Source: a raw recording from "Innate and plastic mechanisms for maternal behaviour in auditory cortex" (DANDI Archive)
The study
The authors image calcium in excitatory or inhibitory neurons of the auditory cortex of female mice while playing pure tones, recorded pup distress calls, or calls morphed to be faster or slower. They ask how much of the cortex's sensitivity to pup calls is innate and how experience with pups and oxytocin shape it.

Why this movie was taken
It is one of many recordings, from a control group testing the effect of hearing calls under the microscope on three consecutive days without co-housing. Mouse NV120 (C57BL/6) is a pup-naive virgin female, here on day 3. In vivo two-photon imaging of a calcium indicator (type not recorded) in excitatory neurons; a cell brightens as calcium rises with firing. Calls with changed inter-syllable intervals were played; the file label includes 61f, listed among the prototypical calls. Sound times are not stored, so brightening cannot be tied to a sound. One grey panel, 230 frames about 0.26 s apart (58.62 s), from raw frames 792-1025 of 2020. A 5-frame running mean (1.3 s) and slight smoothing blur brief events; fine flicker is photon noise. Motion and bleaching are uncorrected. Contrast is fixed; scale and orientation are unknown.

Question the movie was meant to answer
Do excitatory neurons in a pup-naive female's auditory cortex change in brightness while tempo-morphed pup calls are played on the third imaging day, and if so, which cells and how often?

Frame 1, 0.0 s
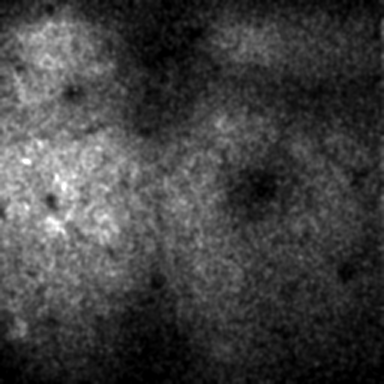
Excitatory neurons of the auditory cortex fill this field, packed in a mesh of their own dendrites and axons, the neuropil. When such a neuron fires, voltage-gated channels admit calcium, the indicator binds it, and the cell brightens quickly, then fades over about a second as pumps clear the calcium. In other studies of auditory cortex, excitatory cells fire sparsely, held in check by inhibitory neurons that respond to the same sounds. The experiment asks whether a female with no pup experience has cells that respond to pup calls, and whether syllable tempo matters to them.

At this moment the neuropil glows diffusely, most strongly on one side of the field, and few cell bodies stand out. One faint ring with a dimmer centre fits a resting neuron whose indicator is kept out of the nucleus. Several compact bright spots and a bright patch beside a small dark hole could be active processes or somata, but could equally be strongly expressing or autofluorescent structures; one frame cannot separate these. The small holes are probably blood vessels in cross-section, and the broad dark zones probably lie beneath surface vessels that block light, so dimness there does not mean silent neurons. This frame serves as the reference for later changes.

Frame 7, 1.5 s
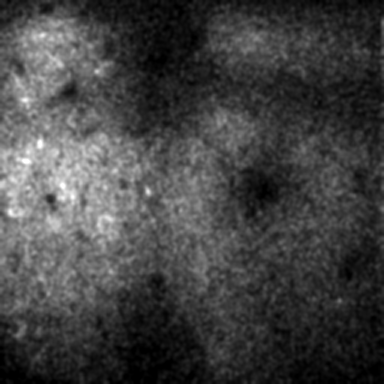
Calcium probably falls in two structures that were already bright at the start, while the surrounding neuropil begins to brighten. The bright patch beside the small vessel fades steadily and has lost more than half of its excess signal by 1.5 s. A rounded soma in the dim corner of the field fades over the same time. Both declines suit pumps clearing calcium after firing that began before the recording, although their onsets were not seen and a shift in focus cannot be excluded. The vessel profiles argue against a large shift, because their outlines vary no more than photon noise would make them.

A compact spot in mid-field switches on at about 1.0 s and stays, so it may be an active process. The neuron near the fading patch shows a cytoplasmic ring around its dark nucleus without overall brightening, as expected for a cell at rest.

The neuropil gains about 3–4% across most of the field by 1.5 s and is still rising. Many dendrites and axons would have to load with calcium together to do this, so it may be the start of a shared volley, either from a sound or from a change in arousal.

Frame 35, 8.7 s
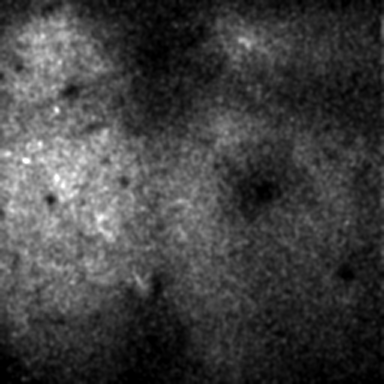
One excitatory neuron gives the clearest firing response so far, and it does so during a shared surge of the neuropil. The neuropil peaks near 2.0–2.3 s, about 6% above its quiet level, and falls back by 3.6 s. The neuron, in a dim part of the field where no cell stood out, starts to brighten at about 1.8 s and peaks at 2.8 s, when its cytoplasm forms a bright cap around the dark nucleus at more than twice the surrounding brightness. It is down by half at about 3.6 s and still faintly visible near 4.6 s. A fast rise and slower fall suit a burst of spikes followed by calcium clearance. The vessels hold their outlines within photon noise, so a focus shift is a weaker explanation. A shared surge with one strongly active cell could be a sound response or an arousal response; sound times would be needed to choose.

The neuropil swells again, more weakly, between about 4.6 and 8.5 s. The neuron below the small vessel keeps its ring throughout, strongest around 7–8 s, which could be modest activity. A V-shaped process begins to brighten at 8.4 s and is clear by 8.7 s, as local calcium entry into a neurite would look.

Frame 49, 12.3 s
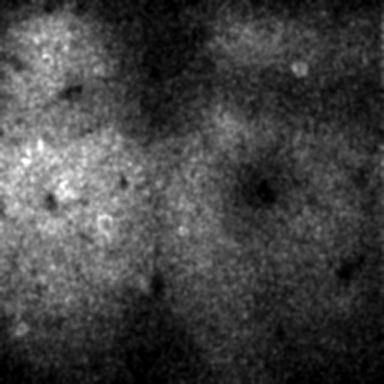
Excitatory neurons begin to fire together again as a new shared surge builds in the neuropil. Between 11.3 and 12.3 s the neuropil rises by about 5–6%, some 10 s after the surge near 2.3 s. The soma in the dim region beyond the large dark zone is the same cell that fired at 2.8 s, in the same place: it brightens from about 11.5 s and is a bright, rounded body by 12.3 s. A second soma, in the dim opposite corner, climbs from about 11.3 s and is at its brightest by 12.3 s; it had been bright at the very start of the recording. Two distant cells rising with the neuropil suggest shared input, perhaps a call, though a movement or arousal response could also recruit them.

The V-shaped process peaks at about 9.7 s and declines slowly, still keeping about half of its signal at 12.3 s. It rose and began to fall while the neuropil was quiet, so its activity is separate from the surges. That course suits calcium entry into a neurite followed by slow clearance, or slow drift through focus. The neuron below the vessel keeps its ring without a distinct transient.

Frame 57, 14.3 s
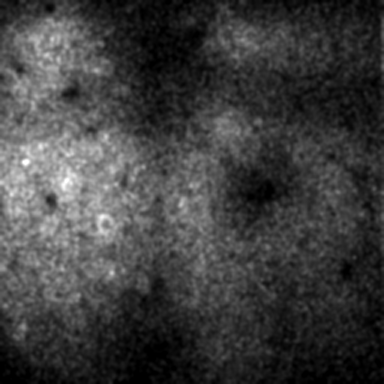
The shared surge peaks and passes, and the two neurons that rose with it lose calcium at different rates. The neuropil reaches about 6% above its usual level at 12.8 s and is back by 14.3 s. The soma beyond the large dark zone peaks at the same moment, as strongly as in its first response, falls to half by about 13.5 s and is gone by 14.1 s. The soma in the opposite corner peaks near 12.5 s and declines more slowly, still holding about half of its excess signal at 14.3 s. A movement that carried tissue out of focus could also treat two cells unequally, but the vessels, which cannot change with calcium, keep their outlines within photon noise. Firing followed by clearance is therefore the better reading for the dim-region soma, which has now responded in two successive surges.

The neuron below the small vessel keeps a complete ring to 14.1 s, at its clearest against the neuropil so far, but it does not flare. Strong neuropil input with few strongly active somata fits sparse coding in auditory cortex, where a sound typically drives high firing in under 5% of neurons at any instant in awake rats [PMC2214813].

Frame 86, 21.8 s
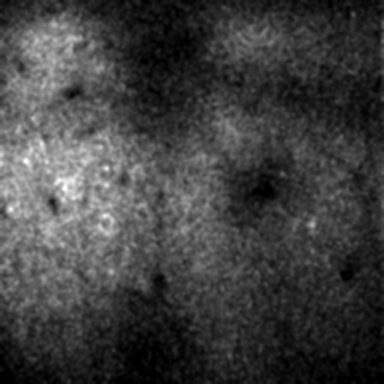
The network is quiet for most of these 7.5 s. The neuropil stays flat, about 1–2% below its usual level, and neither soma that fired near 12.5 s reappears. Quiet stretches like this show how low the background is between the surges.

One neurite is active on its own. The short process beside the lower dark zone is the V-shaped one seen earlier: it brightens from 16.9 s, peaks at about 17.9 s and fades over the next two seconds, leaving only part of its signal at 19.2 s. A rise in about a second and a slower decline suit calcium entry, perhaps from local synaptic input, and no shared surge accompanies it. Focus remains possible because the process is thin.

The patch beside the small vessel resolves into a curved rim near 17.9 s and is a broader bright cluster by 21.8 s, probably a soma's cytoplasm with uncertain added calcium. A thin dark line from this vessel toward the ringed neuron is faintest in brightness near 18.2–18.9 s; it varies little more than photon noise, so it is weak evidence for movement.

From 21.2 s a compact spot lights up beyond the large dark zone and is bright by 21.8 s. It is smaller than a soma, so it is probably a process. The ringed neuron does not flare.

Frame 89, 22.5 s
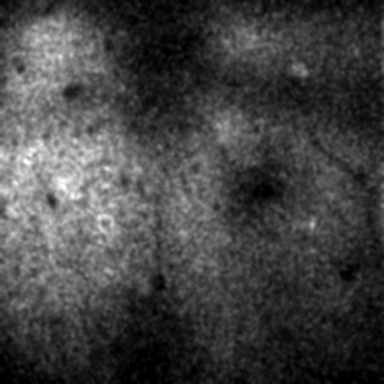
The neuron in the dim tissue beyond the large dark zone fires for a third time, again on a shared surge. Its soma is absent at 21.8 s, appears at 22.0 s and by 22.5 s is twice as bright as its surroundings, in exactly the place where it lit up near 2.8 and 12.8 s. Over the same second the neuropil climbs by about 7%, reaching its third large peak, again roughly 10 s after the last. Spacing this regular suggests a repeated outside event, most simply the sound being played again, although sound times are not stored and a regular movement or arousal response to the sound would keep the same time.

A nearby thin dark line, probably a capillary, is present throughout and varies no more than photon noise, so it gives no sign that a depth shift brought the soma into view. The compact spot beyond the dark zone peaks at about 22.3 s, a little before the soma, and is slightly dimmer by 22.5 s. It may be a process sharing the same input, but it began to rise before the neuropil did. The ringed neuron shows no flare.

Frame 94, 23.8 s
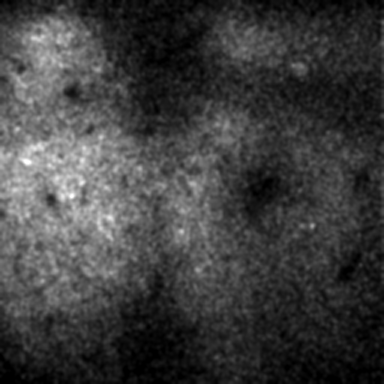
The third response of the dim-tissue neuron follows the course of a calcium transient. Its soma brightens to 23.0 s, just after the neuropil peaks at about 22.8 s, and then declines through 23.6–23.8 s while still visible as a small rounded body. The neuropil returns to its usual level by 23.6 s, so the cell holds its calcium longer than the network around it, as a burst of spikes in one soma would.

The capillary beside it stays within photon noise over the same second and the other vessels keep their outlines, so a large shift in depth is unlikely. This makes firing the better reading, and three responses at about 10 s spacing in one cell make chance unlikely.

The compact spot beyond the dark zone falls to about half by 23.0 s and then lingers, ahead of the soma. A spot in mid-field strengthens from about 22.8 s and could be another active process. The ringed neuron becomes less distinct against the brighter neuropil without flaring, and the patch beside the small vessel loses its bright core; both could reflect a small movement, falling calcium or simply lower contrast.

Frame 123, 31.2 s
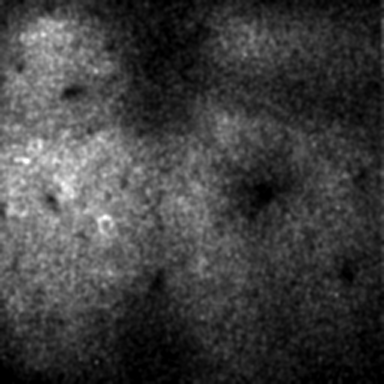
A different excitatory neuron fires in this interval, away from any shared surge. Its soma, at the edge of the bright upper tissue next to the broad dark band, brightens abruptly at about 26.1 s, peaks near 27.1 s at more than twice its surroundings, is down by half at about 27.7 s and is back to rest by 28.5 s. It fills out as a small round body with a brighter side. The neuropil meanwhile stays within about 3% of its usual level, so this is an isolated burst rather than part of a volley. One nearby vessel appears to change shape as the cell brightens, but vessel outlines elsewhere stay within photon noise, so calcium entry is the likelier cause.

The soma in the dim tissue finishes its decline by 25.1 s. The compact spot beyond the dark zone reaches rest at the same time after fading earlier, as clearance predicts.

The ringed neuron is blurred at 29.9 s and has a compact, brighter rim at 31.2 s. The change is small, and one vessel profile far from it loses contrast at 29.2–30.2 s, so a slight movement may contribute. The second spot near the persistent one opens into a small ring by 31.2 s, perhaps a soma cut nearer its middle.

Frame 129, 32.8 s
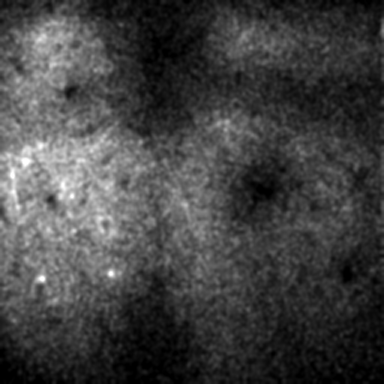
A fourth shared surge begins, and it recruits a different group of structures. The neuropil climbs by about 5% between 31.7 and 32.8 s, again about 10 s after the previous rise. In step with it, a long, beaded process, probably a dendrite or axon, emerges at the tissue edge from 32.5 s, and two compact spots below the ringed neuron brighten sharply, one of them from a faint trace. They could be neurites loading with calcium together under shared input, perhaps branches of one cell. The dim-tissue neuron that answered the three earlier surges stays silent so far.

The ringed neuron's rim is strong to 31.7 s and a faint outline by 32.8 s. Much of that fading is contrast lost to the brighter neuropil, because the rim's own signal changes by only a few percent. It is therefore poor evidence for calcium clearance after a burst. A slight movement of the tissue may contribute, and could also help bring thin processes into view, but the vessel profiles stay within photon noise. Whether the process and spots fade in place will help decide.

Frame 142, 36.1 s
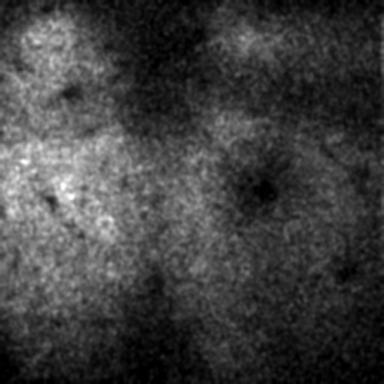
The edge process and the two compact spots behave as one group whose activity follows the neuropil. The neuropil peaks near 33.2 s, about 6% above its usual level, and the process and spots are brightest between 32.8 and 33.5 s. The process fades to nothing by 34.3 s, one spot is down by half at 34.0 s and the other more slowly. A rise with the surge and a fade in place within about a second suit calcium entry and clearance in neurites driven together. Movement of thin structures through focus remains possible, since synapse-sized structures can change brightness with shifts of only a few micrometres [PMC7318612], but the vessels show no matching change.

A second surge follows at about 35.2 s, almost as large and strongest in the upper tissue. The ringed excitatory neuron has a complete, brighter rim at 35.1–35.6 s, and a bright spot beside the small vessel strengthens from 34.6 s and fades by 36.1 s with it. Their timing matches the surge, so modest calcium entry is plausible alongside better focus. The dim-tissue neuron shows only a slight rise, so a surge does not always recruit it.

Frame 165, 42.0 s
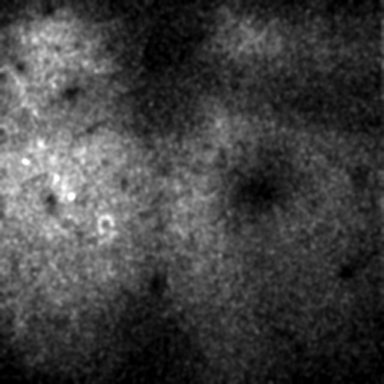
A process beside the small vessel carries the longest-lasting change of this interval. It brightens within half a second at about 37.5 s, holds nearly the same level for about three seconds and falls from about 41.0 s. A plateau that long suits repeated input or sustained calcium in one neurite better than a single short burst, although a structure held in focus would look similar. The neighbouring persistent spot changes little. Another spot close by brightens to about 38.9 s, softens and strengthens again by 41.7 s.

The neuropil stays quiet until about 41.0 s and then rises by about 3% to 42.0 s, more than the quiet background varies. The ringed excitatory neuron joins it: its rim is modest through 41.0 s and forms a brighter, nearly closed ring around a dark nucleus by 41.5–42.0 s, gaining up to about 8%. That would fit a little calcium filling the cytoplasm with the network. A long process in the upper tissue also begins to appear, and a thin dark line beside the vessel becomes visible, though it barely exceeds photon noise. Slight movement could contribute, so the rim remains a candidate rather than a burst.

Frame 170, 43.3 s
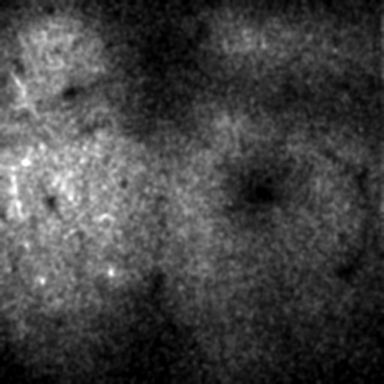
The next large shared surge begins, and it brings back the same neurites as the one near 33 s. After a brief pause at 42.5 s the neuropil climbs steeply, about 4% by 43.3 s. With it a beaded process, probably a dendrite or axon, emerges at the tissue edge at 43.0 s and is strong by 43.3 s, and the two compact spots below the ringed neuron light up together, in the same places as before. This rise comes about 10 s after the last. Neurites driven twice by the same repeated input would do this; so would a movement of the brain that recurs on the same schedule, for instance a twitch to a sound.

The ringed excitatory neuron helps show that some movement is present. Its rim is about 15% dimmer at 43.0 s than at 41.5 s and is lost first on the lower side, leaving an upper arc. Calcium clearance should dim the cytoplasm more evenly, so the soma is probably cut off-centre, though reduced firing under inhibition could add to it. The vessel profiles do not change measurably, so any shift is small. The branched process in the upper tissue is strongest near 42.7–43.0 s.

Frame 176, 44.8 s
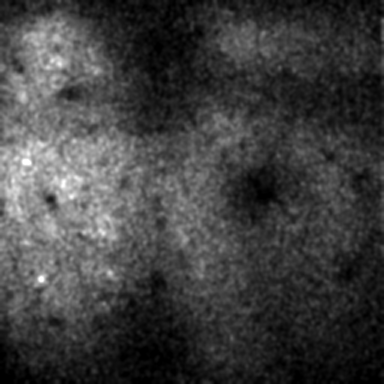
The surge peaks and subsides, and the neurites that rose with it fade at different rates. The neuropil is highest at about 43.9 s, nearly 8% above its usual level, the largest surge so far, and is mostly back by 44.8 s. The beaded process stays strong to 44.0 s and has lost more than half of its signal by 44.5 s. Of the two compact spots, the one nearer the broad lower dark zone falls by half near 44.5 s while the other stays bright to 44.8 s. A fade following the neuropil suits calcium clearance, and unequal fading means the spots need not be branches of one cell. A further small spot between them and the edge process appears only during the peak.

The ringed neuron keeps its upper arc to about 44.3 s and then becomes a mottled patch without a clear nucleus, as a soma cut off-centre would, so the tissue has probably shifted slightly as well. The capillary beyond the large dark zone is most distinct around 43.0–44.0 s, partly because the tissue around it is brighter. In other mice, tones can trigger whisker twitches, and spontaneous whisking comes with subtle body twitches and altered activity in some auditory cortex neurons [PMC13326863], so surge and movement could share one cause.

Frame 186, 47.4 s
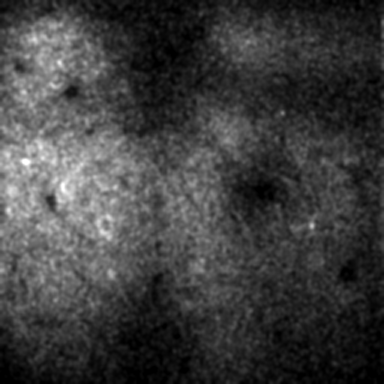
The network is quiet again and individual processes account for most of the change. The neuropil stays within about 1% of its usual level. The compact spot that outlasted the surge declines smoothly, losing half of its excess by about 46.1 s and almost all by 47.1 s. A smooth decay over two to three seconds in one place suits calcium clearance.

Beyond the large dark zone, the compact spot that was bright near 22.3 s returns at the same site, now with a short process: it is absent at 46.1 s, faint at 46.6–46.8 s and bright by 47.4 s. Because it rises without a shared surge this time, it probably has its own input, or a small depth shift brings it into view. A spot near the persistent one is visible from 45.6 s, peaks around 46.1–46.6 s and is gone by 47.4 s, another candidate for brief local calcium entry.

The ringed excitatory neuron recovers from a mottled patch to a clear ring around a dark nucleus at 46.6–46.8 s. A recovery over nearly two seconds is slow for a burst and fits the soma returning to the middle of the slice.

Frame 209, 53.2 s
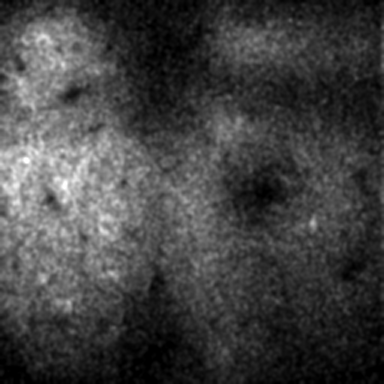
A small process or bouton near the ringed excitatory neuron shows a textbook calcium transient. It is at rest at 49.4 s, rises almost fully within half a second, peaks near 50.4 s at about twice the brightness of its surroundings, is down by half near 51.7 s and back to rest by about 53.0 s. A fast rise with a decay four times longer cannot come from a single flash spread by the running mean, which would be flat and last only 1.3 s. Nor does it follow the ringed neuron, whose rim is blurred at 50.2 s and clear at 51.2–52.2 s. Its size suggests a neurite rather than a soma.

The compact spot beyond the large dark zone fades by 49.1 s and lights up again from 52.2 to 53.2 s in the same place, its third event in the movie. The last one accompanies the network: the neuropil rises by about 2% at 51.7 s and then climbs to about 5% above its usual level by 53.2 s, opening another large surge about 10 s after the last. A patch low in the bright tissue also begins to brighten from 53.0 s. The ringed neuron is patchy by 53.2 s, and the tissue around it looks streaked, so real movement probably accompanies this onset.

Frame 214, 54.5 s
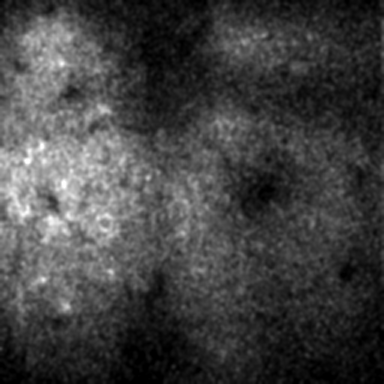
A sixth large shared surge peaks at about 53.8 s, nearly 7% above the usual neuropil level and about 10 s after the one before, and several earlier responders return with it. The process at the tissue edge emerges again, is brightest at 53.8 s and weakens by 54.5 s. One of the two compact spots below the ringed neuron brightens clearly and the other slightly, as they did near 33 and 44 s. A patch low in the bright tissue peaks at 54.0 s. The soma in the dim upper tissue also reappears: it is the neuron that fired near 2.8, 12.8 and 23.0 s, and it now brightens from 53.8 s, reaching about half of its earlier strength by 54.5 s. Cells and neurites that return with successive surges are probably driven by a repeated input, perhaps the sound.

Movement is real here too. The tissue is streaked around 53.5 s and the small vessel loses contrast from 54.0 s, so part of the change in thin processes may be mechanical. The compact spot beyond the large dark zone is gone by 53.8 s. A bright cluster below the small vessel builds from 54.3 s, later than the surge. The ringed excitatory neuron goes from patchy to a closed rim without a flare.

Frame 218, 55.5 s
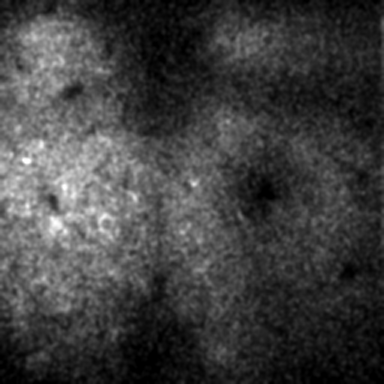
The surge ends, and the dim-tissue neuron completes its fourth and weakest response. Its soma peaks at 54.8 s, about a second after the neuropil, and has fallen by about half at 55.5 s. As in its earlier responses, it outlasts the network around it, which fits calcium clearing slowly from a soma.

A small movement of the tissue is also visible. The small vessel narrows to a slit at 54.8–55.0 s, the only time in the movie when its outline clearly exceeds photon noise, although glow from the cluster brightening along its lower edge may exaggerate this. Weak responses in this interval therefore need caution.

The cluster below the small vessel condenses into a bright core by 54.8–55.3 s and weakens only slightly by 55.5 s. It lies where a patch was already fading at the start of the recording, so it is probably the same soma or group of processes active again. A spot and a short process in mid-field emerge from about 54.8–55.0 s and stay, while the compact spots below the ringed neuron lose their signal. The ringed neuron keeps its rim without flaring. The neuropil falls from about 4% above its usual level to slightly above it.

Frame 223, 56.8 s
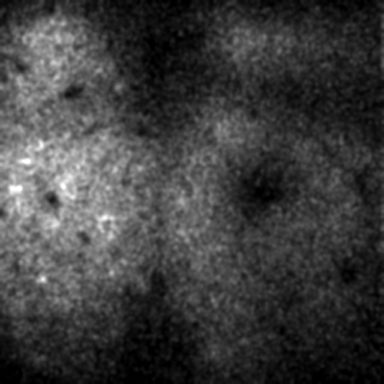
The network falls quiet after the surge, and the cluster below the small vessel loses calcium slowly. The neuropil drops to nearly 3% below its usual level. The cluster weakens from 55.8 s but keeps about half of its excess signal at 56.8 s, so its decay takes more than a second. That suits clearance from a strongly loaded soma or process, but the tissue is still settling, because the small vessel regains its full depth and a dark hole between it and the ringed excitatory neuron deepens sharply to 56.8 s, more than at any other time. The cluster's decline alone therefore does not establish firing.

The mid-field spot and short process that stayed at 55.5 s are lost by about 56.3 s, as a paired spot left of the small vessel and another in the lower tissue brighten from 56.3 s. The lower one is the compact spot that rose with three earlier surges, now active without one. It may have its own input, or the tissue may be returning through its depth. The ringed neuron keeps a closed rim to about 56.1 s, then opens to an uneven arc without flaring, as expected for a soma cut off-centre. The patch beside the vessel opens into a small loop, probably a soma's rim.

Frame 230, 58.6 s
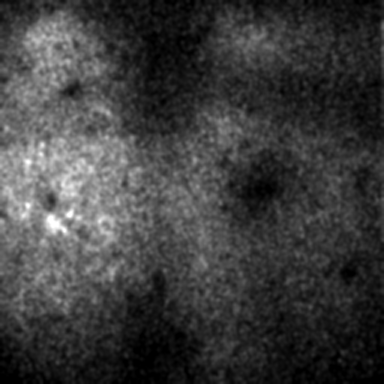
The bright cluster below the small vessel becomes active or returns to view for the last time as the recording ends. It is still moderately bright through 57.9 s, builds from 58.1 s and is intense by 58.6 s, with a short bright spot beside it, perhaps another part of the same process or soma. It was bright in the same place at 0.0 s and around 55 s, so this is a recurring structure rather than a new one. Calcium entry could drive it each time, but the decay is not recorded and tissue position may contribute.

The neuropil does not surge here. It dips to about 6% below its usual level at 57.9 s, its lowest in the movie, and starts to recover by 58.6 s. The vessels also lose a little contrast, so a small shift in depth is likely, with reduced activity an alternative. The lower compact spot peaks near 57.3 s and fades within a second, while the dark hole beside the ringed excitatory neuron is lost by 57.9 s, and that neuron does not flare.

Across the recording, six shared surges about 10 s apart and a few cells that answer them make stimulus-driven, sparse activity plausible in this pup-naive female. Without sound times, no response to a call is proved.

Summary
In excitatory neurons, spikes admit calcium, the indicator binds it, and the cell brightens until calcium is cleared. Here the neuropil brightened together across most of the field six times, at about 2.3, 12.8, 22.8, 33.2, 43.8 and 53.8 s, by roughly 6–8% against the quiet level. Smaller rises came between, near 5–8, 35 and 42 s. The surges differed in size between regions, from nothing to over 10%, so they are not a simple change in laser power.

One soma in the dim upper tissue fired with the first three surges (2.8, 12.8 and 23.0 s), reaching more than twice the brightness of its surroundings, and weakly with the sixth (54.8 s). A corner soma joined at 12.5 s. A process at the tissue edge and two compact spots rose with the last three surges. Other events stood alone: a soma at 26–28 s, a V-shaped process at 9.7 and 17.9 s, and a small neurite at 50.4 s with a fast rise and slow decay.

Vessel profiles mostly varied no more than photon noise, so large movement is unlikely. Small shifts probably occurred, most clearly around 53–55 s, and one ringed neuron sharpened and blurred without a convincing burst. The cluster bright at 58.6 s was also bright at 0.0 s and 55 s.

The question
The movie answers it partly. Excitatory neurons do change in brightness. The clearest is the dim-tissue soma, with four events; the edge process and one compact spot had three on the surge schedule, the other spot two and a weak third; the soma at 27 s and the neurite at 50 s had one each. Most other cells showed no clear burst. The regular spacing of about 10.2 s suggests that the network followed a repeated stimulus, probably the sound. A similar but weaker rhythm appears in two other recordings of this mouse and not in two other mice. Without sound times, neither a response to calls nor an effect of tempo is established.

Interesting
1. Six surges about 10 s apart may be sound responses of the whole local network, or a body twitch and arousal change set off by each sound, as tones do for whisking in other mice [PMC13326863]. I favour a sound-locked event fairly strongly, its direct auditory origin only moderately. Stored sound times with video of the face would separate them.

2. The dim-tissue soma answered surges one to three strongly, four and five hardly at all, and six weakly, while the edge process and spots answered only the last three. Different calls or tempos may recruit different cells, or a small drift may have changed what was in focus. I am unsure. Sorting trials by call, with a calcium-insensitive second label, would test it.

3. The ringed neuron dimmed against the neuropil as the last three surges rose. Inhibition may suppress it, or it may move off-centre in the slice; its lopsided rim at 43 s favours movement, at least in part. Fast imaging of several depths would show which.

